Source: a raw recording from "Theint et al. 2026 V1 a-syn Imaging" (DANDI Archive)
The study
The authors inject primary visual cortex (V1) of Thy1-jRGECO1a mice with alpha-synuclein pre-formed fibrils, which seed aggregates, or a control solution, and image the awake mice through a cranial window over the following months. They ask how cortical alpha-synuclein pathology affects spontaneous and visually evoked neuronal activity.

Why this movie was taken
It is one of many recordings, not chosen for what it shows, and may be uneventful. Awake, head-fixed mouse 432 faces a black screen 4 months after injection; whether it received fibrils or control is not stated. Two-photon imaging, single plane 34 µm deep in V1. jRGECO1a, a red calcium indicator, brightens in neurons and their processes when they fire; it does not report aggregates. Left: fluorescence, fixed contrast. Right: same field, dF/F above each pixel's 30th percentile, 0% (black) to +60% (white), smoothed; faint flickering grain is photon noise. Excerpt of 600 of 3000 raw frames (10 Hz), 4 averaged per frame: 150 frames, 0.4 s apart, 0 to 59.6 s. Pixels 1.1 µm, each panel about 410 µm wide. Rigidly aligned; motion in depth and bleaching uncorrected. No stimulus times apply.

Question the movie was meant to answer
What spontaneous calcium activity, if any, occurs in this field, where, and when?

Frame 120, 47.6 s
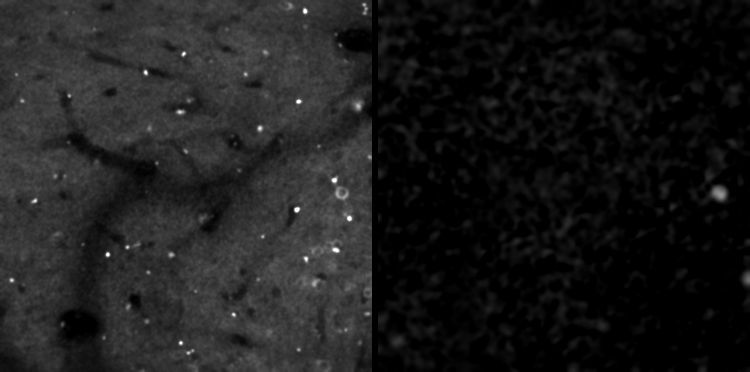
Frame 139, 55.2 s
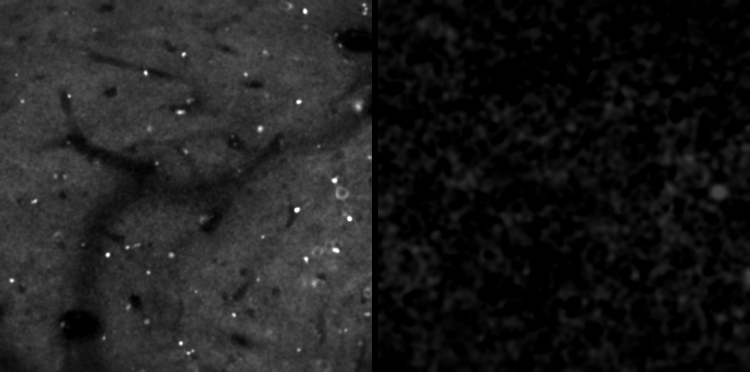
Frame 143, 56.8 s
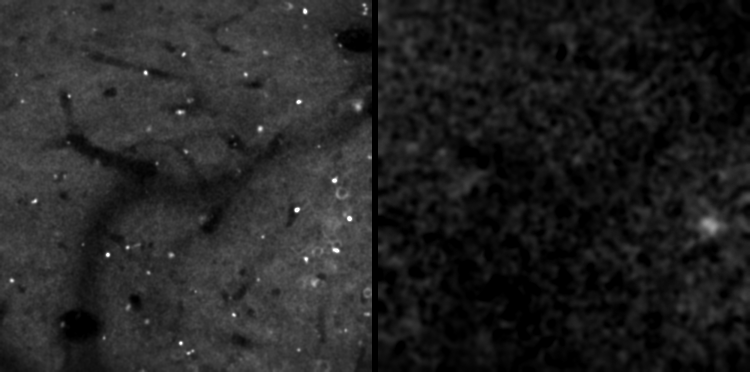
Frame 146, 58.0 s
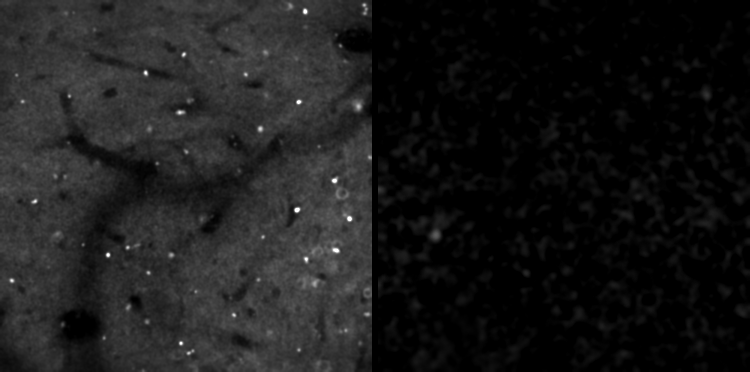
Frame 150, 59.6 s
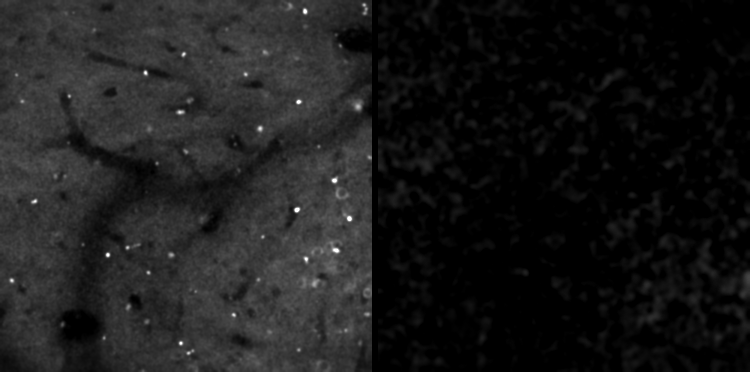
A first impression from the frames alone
The largest somatic burst reveals what may be the cell's own arbor, spread horizontally and ending in a curved loop. Seen: in the frame where the soma exceeds 60%, thin lines appear on several sides. One runs diagonally away from the soma, and a separate streak with a loop-like curve lies on the order of 150 µm away. The field is otherwise dark. Inference: spikes may be invading dendrites and axon lying in the imaging plane, which would fit a tangentially spread layer 1 interneuron better than a displaced pyramidal cell. The distant loop may belong to another neuron, since continuity is not visible.

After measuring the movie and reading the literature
Active cell lights nearby branches, not distant loop
In one movie of one mouse, a nerve cell near the brain surface lit up thin branches beside it in 10 of 12 of its other activity bursts, but a loop-shaped streak farther away, seen in its biggest burst, rose clearly in only 1 of those 12 and probably belongs to something else.

What is untested comes first. No voltage recording, z-stack or stain exists, the source paper could not be opened, and this is one cell in one movie. The cause and the cell type are therefore inferred.

The first reader saw one frame in which a bright cell seemed to reveal its branches and, farther off, a curved loop. The picture is real: frame 137 holds the cell's largest event of the clip, and the lines are in both panels.

Do the lines belong to the cell? I fixed their positions on frame 137, left out its neighbours, and looked at the cell's 12 other events. The four proximal lines together rose above the 95th percentile of quiet frames in 10 of 12, and none of 71 quiet frames exceeded the event median. Two events failed, one of them large (frame 75). Single lines are less reliable (4 to 9 of 12), and one brightened in frame 5 with the soma nearly quiet. An average that omits frame 137 still draws a short stub that forks, and straight processes from the other side, followed patchily for about 60 to 90 µm. An earlier fixed-angle scan found nothing at the angles I chose.

Could the focus have jumped? Frame 137 correlates poorly with the mean image, but only because of the bright soma: with it masked the frame is typical, and 20 landmarks are stable. Event frames do move slightly more, yet soma activity explains the lines best.

The loop behaves differently. It passed the threshold in 1 of 12 other events, and 23 of 71 quiet frames beat its event median. The line toward it fades before it. Another neuron's process, active by coincidence, is the likeliest explanation. A branch recruited only by the strongest burst remains possible, because branch-specific failure is known in slices, but one event cannot show it, and only 600 of 3000 raw frames were seen.

The interneuron reading is weaker than proposed: this mouse line labels mainly pyramidal cells, and excitatory cells at the layer 1-2 border have oblique dendrites. It is not excluded.

In the other movies, 22 of 40 active cells had a line that held up in unused frames, at least one in each of 5 movies; 18 of 40 did not. Dendritic calcium that follows the soma and fades with distance is established in vivo (PMC6664352), so nothing new in principle is left. Whether the mouse received fibrils is unknown, so nothing here bears on pathology.

Result: the observation stands, the cell's own nearby branches are supported, the loop as part of them is not, and the finding is ordinary.

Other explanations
1) Layer 1 interneuron (first reader). For: 34 µm nominal depth, processes spread in the plane. Against: GABAergic cells are generally not accessible in these lines; forked stub (by eye). About 20%; no stain, not excluded.
2) Loop is the cell's own distal branch, recruited only by its largest burst. For: coincidence with the largest event (template z 8.8 in frame 137; next frames 3.5 and 3.2); branch-specific failure of spike-driven calcium exists in slices; weak loop-bottom correlation 0.17, p=0.024. Against: 1 of 12 other events; soma-proportional response would be about 0.47 of frame 137, loop gave -0.03 and 0.06, proximal lines 0.20-0.38, so even the proximal lines fall below proportionality and a steep threshold is not excluded; no continuity. About 15%.
3) Other cells' processes by coincidence. Line-like peaks occur in 43% of frames; two or more in the loop's region in 14 of 150 (includes neuropil and edges). Favoured for the loop, rejected for the proximal lines as a group by 10 of 12.
4) Focus or motion. Against: frame 137 shift 0.05 px, 3rd percentile; its low whole-field correlation (2nd percentile) vanishes when the soma is masked (56th percentile), and 20 landmarks deviate less than usual (3rd percentile). Still for it: event frames have more shift than quiet ones (0.19 vs 0.14 px) and the proximal signal correlates 0.21 with shift, but with soma, shift and sharpness together soma dominates (betas 0.65, 0.25, 0.24). The loop window's correlation is low in frame 137 (9th percentile), as expected if the loop itself brightens, but not proof. Under 5% for the proximal lines, about 5% for the loop.
5) Noise: rejected for the proximal lines.

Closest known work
PMC6664352 (opened, passages), nearest: review of in vivo dendritic calcium; in L2/3 V1 cells it scales with spike number and fades by 200-250 µm. Same: soma-locked, distance-limited signals. Differs: whole-cell recording and dye, anesthetised. Left as new: nothing in principle, only one more cell, in awake Thy1-jRGECO1a cortex at 34 µm.
PMC5742574 (opened, passages): L2 marginal neurons with oblique or no apical dendrites invading L1. Same: possible cell type. Differs: temporal cortex slices, no calcium imaging.
PMC6181368 (opened, passages): Thy1-jRGECO1a lines, expression mainly pyramidal. Differs: passages read give no soma-dendrite analysis.
PMC8979587 (opened, passages): branch-specific failure of bAP calcium in L2/3 cells, slice; bears on the loop.
PMC6974354 and PMC6226614: not opened, abstracts only.

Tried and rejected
Went against or gave nothing: fixed-angle split-half gave SW 0.6 and 0.5, NE -1.2 and -1.3 null SD. The angles were set by hand and the scan is contaminated by the soma and stub; I replaced it with lines fitted on frame 137, which is a change made after seeing a failure, so the 12-event count and random-position null are the checks to trust. Loop-streak seed without frame 137 gave a different blob and line, top frames 7, 8, 17. First process score in other movies (z to 27.9) is inflated by soma shape and neighbours; replaced by the held-out count.
Processing: 4 raw frames averaged per 0.4 s frame, so order of soma and process and single spikes are lost. Smoothing thickens lines but cannot tie them to the soma. The 30th-percentile baseline of the right panel could not create them, since they are in the left panel; my own dF/F used the same percentile, local flanks cancel whole-field shifts. Excerpting (600 of 3000 raw frames) limits the loop to 13 soma events including 137; the remaining 2400 raw frames could show it again. No duplicate frames.

